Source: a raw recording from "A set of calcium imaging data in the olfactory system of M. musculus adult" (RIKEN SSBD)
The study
In vivo two-photon GCaMP imaging of the adult mouse olfactory system, from sensory neurons to mitral/tufted cells, comparing activity during nasal airflow and during odors at several dilutions.

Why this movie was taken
It is one trial of an odor series, not chosen for what it shows. The mouse is tracheotomized, with artificial sniffing (inferred, one cycle per 0.6 s, about 6 frames). GCaMP3 (brighter when calcium rises) is in mitral/tufted cells, inferred to be dendrites in glomeruli. Valeraldehyde 1:100 (inferred from the label) lasts 12 s; onset near 55 s, so end near 67 s, is inferred, not recorded. Both panels show the same 286 x 24 µm strip, about 0.66 µm per displayed pixel. Top: fluorescence (gray). Bottom: dF/F against the 48-53 s mean: black no change, red +30%, yellow +80%, white +150% or more, blue -25%, cyan -50%. There are 292 frames, 0.096 s apart, each the mean of 3 scans, covering 48.0-75.9 s of an 81 s recording. Blurring limits fine detail; motion and bleaching are uncorrected, so drift can mimic signal.

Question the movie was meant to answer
Does calcium in this strip change around the odor period or with the sniff cycle, and if so where, when and in which direction?

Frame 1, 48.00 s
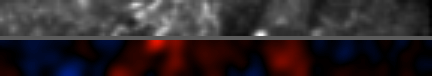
Mitral and tufted cells, the output neurons of the olfactory bulb, each send a branched apical dendrite into a glomerulus, where olfactory sensory axons, typically sharing one receptor type, release glutamate onto it. Depolarization and spiking bring calcium into these tufts, and GCaMP3 brightens as it binds that calcium. Local interneurons restrain both the sensory terminals and the tufts, so odor can push a glomerulus up or down. In other work, sensory neurons also respond to airflow itself, so each artificial sniff may drive rhythmic input without odor. This trial asks how valeraldehyde, expected about 7 s from now, changes that ongoing activity.

The circuit is at pre-odor baseline but not uniform. Bright, tangled processes, probably a dendritic tuft, are separated by a dim gap from a smoother, fainter patch that may belong to a second glomerulus. Both domains sit modestly above their own 48–53 s mean, at most around +30%, while the flanking neuropil is near or slightly below it. Shared elevation confined to these two domains would fit one phase of sniff-driven input, but a single frame cannot separate that from spontaneous activity, noise or slight tissue movement. The small, very bright spot near the gap could be a cell body or a dendrite in cross-section.

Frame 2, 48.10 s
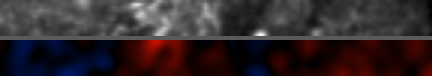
The two putative glomerular domains part ways, which weakens the earlier idea that one sniff phase was lifting both. The tangled tuft stays above its own mean, by about 5 to 10% overall and slightly over 20% at its strongest, whereas the fainter patch across the gap falls from about +9% to about +3% within 0.1 s. GCaMP3 takes about 0.2 s to dim in other cells (PMC4630588), so part of a real transient should still be visible one frame later. The step is only a few percent, so it could mix fading calcium with photon noise, and the same goes for the tissue beyond the patch, which moves from its mean to about 5% above.

Only the tuft's elevation clearly repeats across both frames, so it is the better candidate for ongoing activity in mitral/tufted dendrites. Two frames cover about a third of a sniff, too little to show any rhythm.

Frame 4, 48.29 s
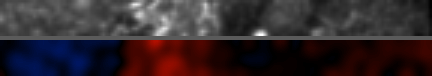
The mitral/tufted dendrites of the tangled tuft hold their calcium above the baseline mean for a third 0.1 s step, and the rise now spans more of the domain. At 48.10 s it was strongest in the left half of the tuft. By 48.29 s its lower middle has strengthened and the right-hand branches are weakly raised too. The left part averages about +11%, with spots near +20%, and the right-hand branches about +8%. The processes stay in place, and the rise fills the domain rather than forming paired light and dark edges along branches, so calcium is a better explanation than movement, though the change within the tuft is still close to noise.

The tissue bordering the tuft on the left stays about 5% below its mean and may be a separate glomerulus rather than plain neuropil. Opposite signs across a fairly sharp border would fit neighbouring glomeruli at different sniff phases, but only half a cycle has passed. The patch across the gap stays near its mean.

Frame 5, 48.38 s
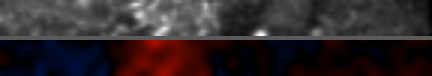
The mitral/tufted dendrites of the tangled tuft keep their calcium above baseline for another 0.1 s, at about +10 to +15% across the left and middle and about +5% in the right-hand branches. About 0.4 s, or two-thirds of a sniff, has passed with the tuft raised in every frame viewed. That persistence fits GCaMP3's slow release of calcium, so this could be one sniff-driven transient outlasting its input, or a spontaneous burst. A fall and a second rise in the next cycle would favour the sniff.

The tissue on the left moves back toward its mean. The shift is only 2 to 3%, within frame-to-frame flicker, so it weakens the idea of a separate glomerulus held down as a unit. The patch across the gap, at or just below its mean, still shows no clear response.

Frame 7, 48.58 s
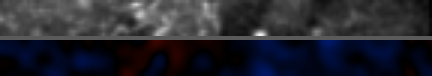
The mitral/tufted dendrites of the tangled tuft lose most of their raised calcium, ending the elevation present since the first frame. The left part of the tuft falls in two steps, from about +11% to +6% to +2%, and the right-hand branches from about +5% to their mean. Its bright processes dim without moving sideways, so calcium is probably being pumped out or buffered as excitation wanes. A decline spread over 0.2 s is compatible with GCaMP3's slow dimming.

The patch across the gap and the tissue beyond it also slip, to about 4% below their means. The tissue beyond has fallen by about 6 points, not much less than the tuft's 9, so part of the decline is shared. A small focus shift could contribute, or the same phase of the sniff could be ending in both places. Almost one sniff period has now passed, so the end of a sniff-driven transient is possible, but only a renewed rise would show a rhythm.

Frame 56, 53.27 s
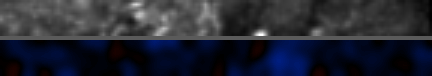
Mitral/tufted dendrites already follow the artificial sniff before the expected odor, most clearly in the tissue beyond the patch. Its calcium rises and falls by about 4 to 5% roughly every 0.6 s, with crests such as 50.01, 50.68 and 51.84 s, and the far end moves with it. The tuft carries a weaker ripple of about 3%, peaking at nearly the same time or slightly later. Sensory axons and mitral/tufted cells lock to breathing without added odor in other work (PMC7378796), partly because sensory neurons feel air pressure (PMC8007577), so airflow is a likely driver. The left tissue shows no such ripple, which argues against a shared focus wobble.

Slower changes ride on top. The left tissue rises alone to about +13% at 51.26 s and is back near its mean by 51.5 s, probably a spontaneous burst. The patch drifts from about +5% between 49 and 51.5 s to 5 to 9% below its mean by 52.3 to 53.3 s. Eased tonic excitation or more local inhibition could lower it. Any odor response must be judged against this moving baseline.

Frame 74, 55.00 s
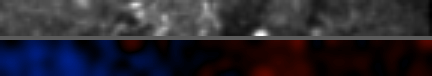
Mitral/tufted dendrites in the fainter patch across the gap have gone through a brief calcium rise before the expected odor. From about 9% below its mean at 53.27 s, the patch recovered to near its mean, then reached about +12% around 54.5 to 54.7 s, with spots near +18%, and eased to about +6% by 55.00 s. The peak filled the patch and stopped at its borders while the flanking tissue stayed near its mean, which favors local excitation over movement and supports a separate glomerulus. The slow decline fits GCaMP3 dimming after a burst of input. The patch shows no regular sniff rhythm in this baseline, so a spontaneous burst is more likely than one sniff. Its earlier low state was temporary.

Tissue left of the tuft slides from about +5% to −8% over this last cycle, while the tuft returns close to its mean. Inhibition could lower the left side; a slight focus change is also possible. The tissue beyond the patch stays within its small airflow ripple. None of this can yet be credited to valeraldehyde.

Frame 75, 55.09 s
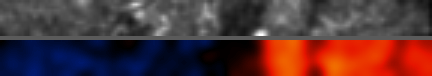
Mitral/tufted dendrites in the fainter patch and in the tissue beyond it take up calcium together and abruptly, the first change here far larger than the baseline swings. Within 0.1 s the patch climbs from about +6% to +40 to 48%, and the tissue beyond it from near its mean to about +25 to +45%. Such speed probably reflects synchronous glutamate release from sensory axons, driving depolarization and spikes. The surge begins about 0.3 s after the last small crest of the airflow rhythm beyond the patch (54.81 s), as the next one should be building, so the sniff may have carried the odor in.

The rise stops at the dim gap: the tangled tuft stays slightly below its mean, and tissue to its left about 7% below. A weaker seam separates the patch from the tissue beyond, where fine processes now stand out. I would therefore correct "neuropil" to one or more additional glomeruli. The bright spot stays put, which argues against a sideways shift.

The timing fits valeraldehyde arrival, but odor onset is inferred; persistence over several sniffs would strengthen that reading.

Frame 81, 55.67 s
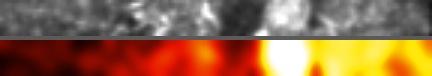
Valeraldehyde input, if it arrived on schedule, has now recruited mitral/tufted dendrites on both sides of the gap, with different strengths and delays. The patch climbs from about +40% to +150% or more in its core by 55.29 s and stays at the top of the scale, so its true peak is hidden. The tissue beyond peaks at 55.38 s near +130%, then eases to about +95%, probably through local inhibition or the pause between inhalations.

The tuft follows about 0.2 s later, so the gap did not mark the response's limit, as the last note implied. Its rise begins along the right-hand branches, spreads across the tuft to about +30% on the left and +50% on the right by 55.48 s, then slips by 5 to 6 points. Branches brighten in place, favoring calcium over movement. The delay may reflect sensory axons with lower odor sensitivity or a slower relay through local neurons. Tissue on the left climbs from about −7% to +14%, peaking with the tuft, and the gap rises to about +20%, so out-of-focus light may contribute. One sniff has passed; repeated sniff locking remains untested.

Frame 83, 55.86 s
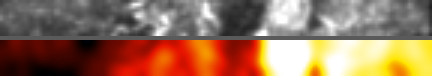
Mitral/tufted dendrites in the tissue beyond the patch receive a second wave of excitation before the first has cleared. After easing to about +95%, this region rises to about +125% by 55.77 s and +130% by 55.86 s. The strongest gain, to about +150%, lies along its fine branching processes, which brighten in place. Glutamate release probably resumed with the next inhalation: the new rise begins about 0.6 s after the abrupt one at 55.09 s, one sniff period. This is the first hint of sniff-locked odor drive, but one repeat cannot exclude a delayed local burst.

The patch remains at the top of the scale, so any matching rise there is hidden. The tuft has sagged by about 10 points, to about +20% on the left and +40% on the right at 55.77 s, and is just turning up again, still behind the tissue beyond. Tissue on the left slips from about +14% to +5 to +7% while the responding region brightens, which weakens my suggestion that out-of-focus light caused its small gain; a weak input timed with the tuft fits better.

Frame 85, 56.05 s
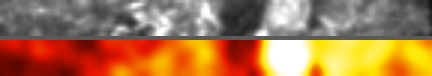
Mitral/tufted dendrites of the tuft are carried through a second wave of calcium entry as the first-responding tissue passes its peak. The tuft gains about 15 to 18 points in two 0.1 s steps, reaching about +60% in its right-hand branches and +75% in their brightest stretches. This crest comes about 0.2 s after the second one beyond the patch, much the same lag as in the first wave, and about 0.6 s, one sniff period, after the tuft's own first crest. A repeated order strengthens the case for sniff-locked odor drive, with later-arriving or relayed input to the tuft.

Tissue on the left also rises, from about +7% to +21%, most in its upper part, where bright spots strengthen in place. That is beyond recent flicker and, like the first wave, keeps time with the tuft, suggesting weak, delayed excitation. Meanwhile the tissue beyond the patch eases to about +95%, and the gap barely changes, arguing against scattered light; a focus tilt could still contribute. The patch remains off scale.

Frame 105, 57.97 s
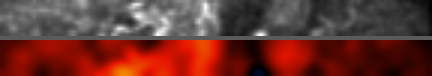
Mitral/tufted dendrites respond once per sniff, but the first-responding domains have lost most of their initial calcium signal. The tissue beyond the patch crests at 56.44, 57.01 and 57.59 s, each wave smaller: about +86%, +59% and +41%, falling to about +10% or just above between the later ones. The patch drops from off scale through +100% to about +20% at 57.97 s. The tuft declines less, swinging between about +20 and +45%. If odor is still present, adaptation in the nose is a strong candidate, since prolonged odor weakens glomerular responses mainly at the sensory neurons in other work (PMC4585128); presynaptic and local inhibition could add to it.

With the patch back on scale, its rhythm appears: it crests at 57.11 and 57.68 s, within 0.1 s of the tissue beyond. The tuft crests at 56.63, 57.30 and 57.88 s, about 0.2 to 0.3 s after it, and tissue on the left keeps time with the tuft, reaching about +20%. These staggered phases rule out uniform brightness changes and favor sniff-locked input, although a rhythmic focus tilt could contribute.

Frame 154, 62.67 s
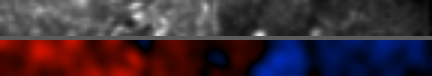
Mitral/tufted dendrites in the first-responding domains have lost their odor-evoked calcium and fallen below baseline, although valeraldehyde should still be present until about 67 s. The patch drops below its mean at about 59 s and now sits 10 to 15% under it; the tissue beyond follows after about 60.7 s and ripples weakly between about −2 and −10%. In other work, suppressed calcium in these dendrites nearly always came with reduced glutamate input (PMC8059884), so adapted or presynaptically inhibited sensory axons, no longer supplying even their resting drive, are a good explanation; local interneurons or focus drift may contribute.

The tuft and the left tissue, by contrast, keep pulsing with every sniff. The tuft's crests shrink from about +30% to about +12%, most recently from its 62.09 s crest to its mean at 62.38 s and partly back. The left tissue barely declines: it still swings between about +2 and +20%, its crests timed with the tuft's, so weak excitation outlasts the stronger responses. These opposite signs exclude uniform bleaching, though not a focus tilt.

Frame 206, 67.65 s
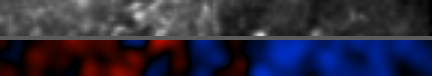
Sniff-locked excitation of the tuft and the left tissue runs on until about 67 s and then fades within two cycles. Until then both still pulse every 0.6 s with little decline: the left tissue swings between about +3 and +15%, the tuft between just below its mean and about +10 to +16%. The last full wave crests at 66.89 s. The next, near 67.5 s, reaches only about +10% in the tuft and +6% on the left, and by 67.65 s both are near their means. The drive therefore falters just when valeraldehyde should end, as expected if each inhalation had been delivering odor.

The patch lies 10 to 18% and the tissue beyond 10 to 15% below their means, with almost no rhythm left. Reduced sensory input or inhibition could explain this; focus drift remains possible.

Within the tuft a fixed mosaic has also emerged: one oblique process at its upper edge stands at about +15 to +20% while the right-hand branches sit slightly below baseline. Sideways tissue movement explains little of this pattern, so dendrites may differ in calcium, or the focus may have shifted.

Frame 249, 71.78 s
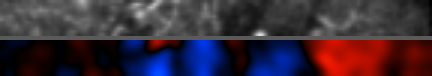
Mitral/tufted dendrites beyond the patch have escaped their suppression and now fire calcium waves with every sniff. After a hint of recovery at 67.85 s, crests climb over successive sniffs, about +26% at 68.52 s, +36%, +48%, then about +50% by 70.34 s, and hold there. The most recent rises from about +19% to +50% at 71.49 s and falls to +23%. The far end follows at about half the size. Growth over several sniffs suggests sensory axons regaining responsiveness, or inhibition lifting, as odor clears, so that airflow or lingering odor drives the dendrites again.

The patch stays about 5 to 15% below its mean, with only a ripple small enough to be scattered light, so the two odor responders have separated, supporting distinct glomeruli. The tuft has lost its sniff rhythm. Its right-hand branches and lower middle deepen to about −15% while the oblique upper process stays near +11%, a contrast that uniform bleaching or sideways movement cannot make. The left tissue also lost its pulses, passing through a smooth rise to about +10% around 69 s before settling near its mean.

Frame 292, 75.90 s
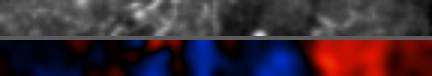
Mitral/tufted dendrites beyond the patch are still being driven once per sniff about 8 to 9 s after valeraldehyde's expected end. Their calcium sinks to about +15% at 75.52 s, climbs to about +33% at 75.80 s, with brighter processes near +40%, then turns down, while the far end follows weakly. Crests have recurred every 0.6 s without a gap and held near +50% until about 73 s before shrinking, so an isolated spontaneous burst is excluded and the drive is waning. The same tissue already followed the sniff before odor, but by only 4 to 5%, so this looks like an airflow response enlarged roughly fourfold on a raised calcium level; lingering odor could add to it.

The patch stays about 10 to 15% below its mean, without a clear rhythm. The tuft recovers partly: its right-hand branches and lower middle remain about 11% below, its left part is near its mean, and the oblique process is still slightly raised. Tissue on the left wavers near its mean. Recovery therefore remains domain-specific and incomplete at the end of the clip.

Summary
Mitral/tufted dendrites receive glutamate from sensory axons in glomeruli, while local interneurons restrain both. GCaMP3 in this strip reports the resulting dendritic calcium. Before odor, the tissue beyond the patch already rose and fell by 4 to 5% with each 0.6 s sniff, the tuft more weakly, while the patch and left tissue varied irregularly. At 55.09 s the patch and the tissue beyond surged together, to at least +150% and about +130%; the tuft followed about 0.2 s later at +50 to 60%, and the left tissue at about +20%. Each sniff then brought another wave. The patch and the tissue beyond faded within a few seconds and fell below baseline by about 59 and 61 s, probably through sensory adaptation and perhaps inhibition. The tuft and left tissue pulsed until about 67 s, then stopped. From 68.5 s the tissue beyond rebounded, pulsing up to about +50% with each sniff until the end, while the patch and parts of the tuft stayed below baseline.

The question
Yes, within the limits of inferred timing. Calcium rises with the odor in all domains, first in the patch and the tissue beyond, then in the tuft and left tissue; the first two later drop below baseline. After odor, only the tissue beyond rises strongly. Sniff locking is clear before odor (beyond, weakly tuft), during odor (all domains) and in the rebound. Three other trials of the same odor show the same sequence. Their response onsets differ by up to 0.4 s, yet fall at nearly the same phase of the preceding sniff rhythm, so inhalation gates odor arrival. Fluorescence starts each trial at similar levels and the late dimming pattern in the tuft repeats, so bleaching or random drift is unlikely; an odor-linked focus or blood-flow change is not excluded. Sniff phase and odor times were not recorded, and there is no odor-free control.

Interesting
First, the tissue beyond the patch rebounds 1 to 2 s after the inferred odor end, growing over several sniffs to about four times its pre-odor rhythm. Sensory axons may recover from adaptation or depolarization block as odor thins, or the dendrites may escape inhibition. The rebound is near certain; its cause is unknown. Recording odor concentration, testing weaker dilutions and imaging sensory terminals would separate these.

Second, the patch and the tissue beyond rise together, yet only the latter follows airflow before odor and rebounds after it. They are probably glomeruli with different receptors, perhaps differing in mechanical sensitivity. Delivering odor-free air at several flow rates and labelling the glomeruli would test this.

Third, odor shifts timing between domains. The tuft lags the tissue beyond by less than 0.1 s before odor, by about 0.2 s during the strong response, and by about 0.1 s late in the odor period, in all four trials. This suggests that odor advances the beyond tissue's phase or delays the tuft's. I am fairly confident in the change, less so in its cause, since GCaMP3 is slow. Faster imaging with recorded sniffs across concentrations would test it.

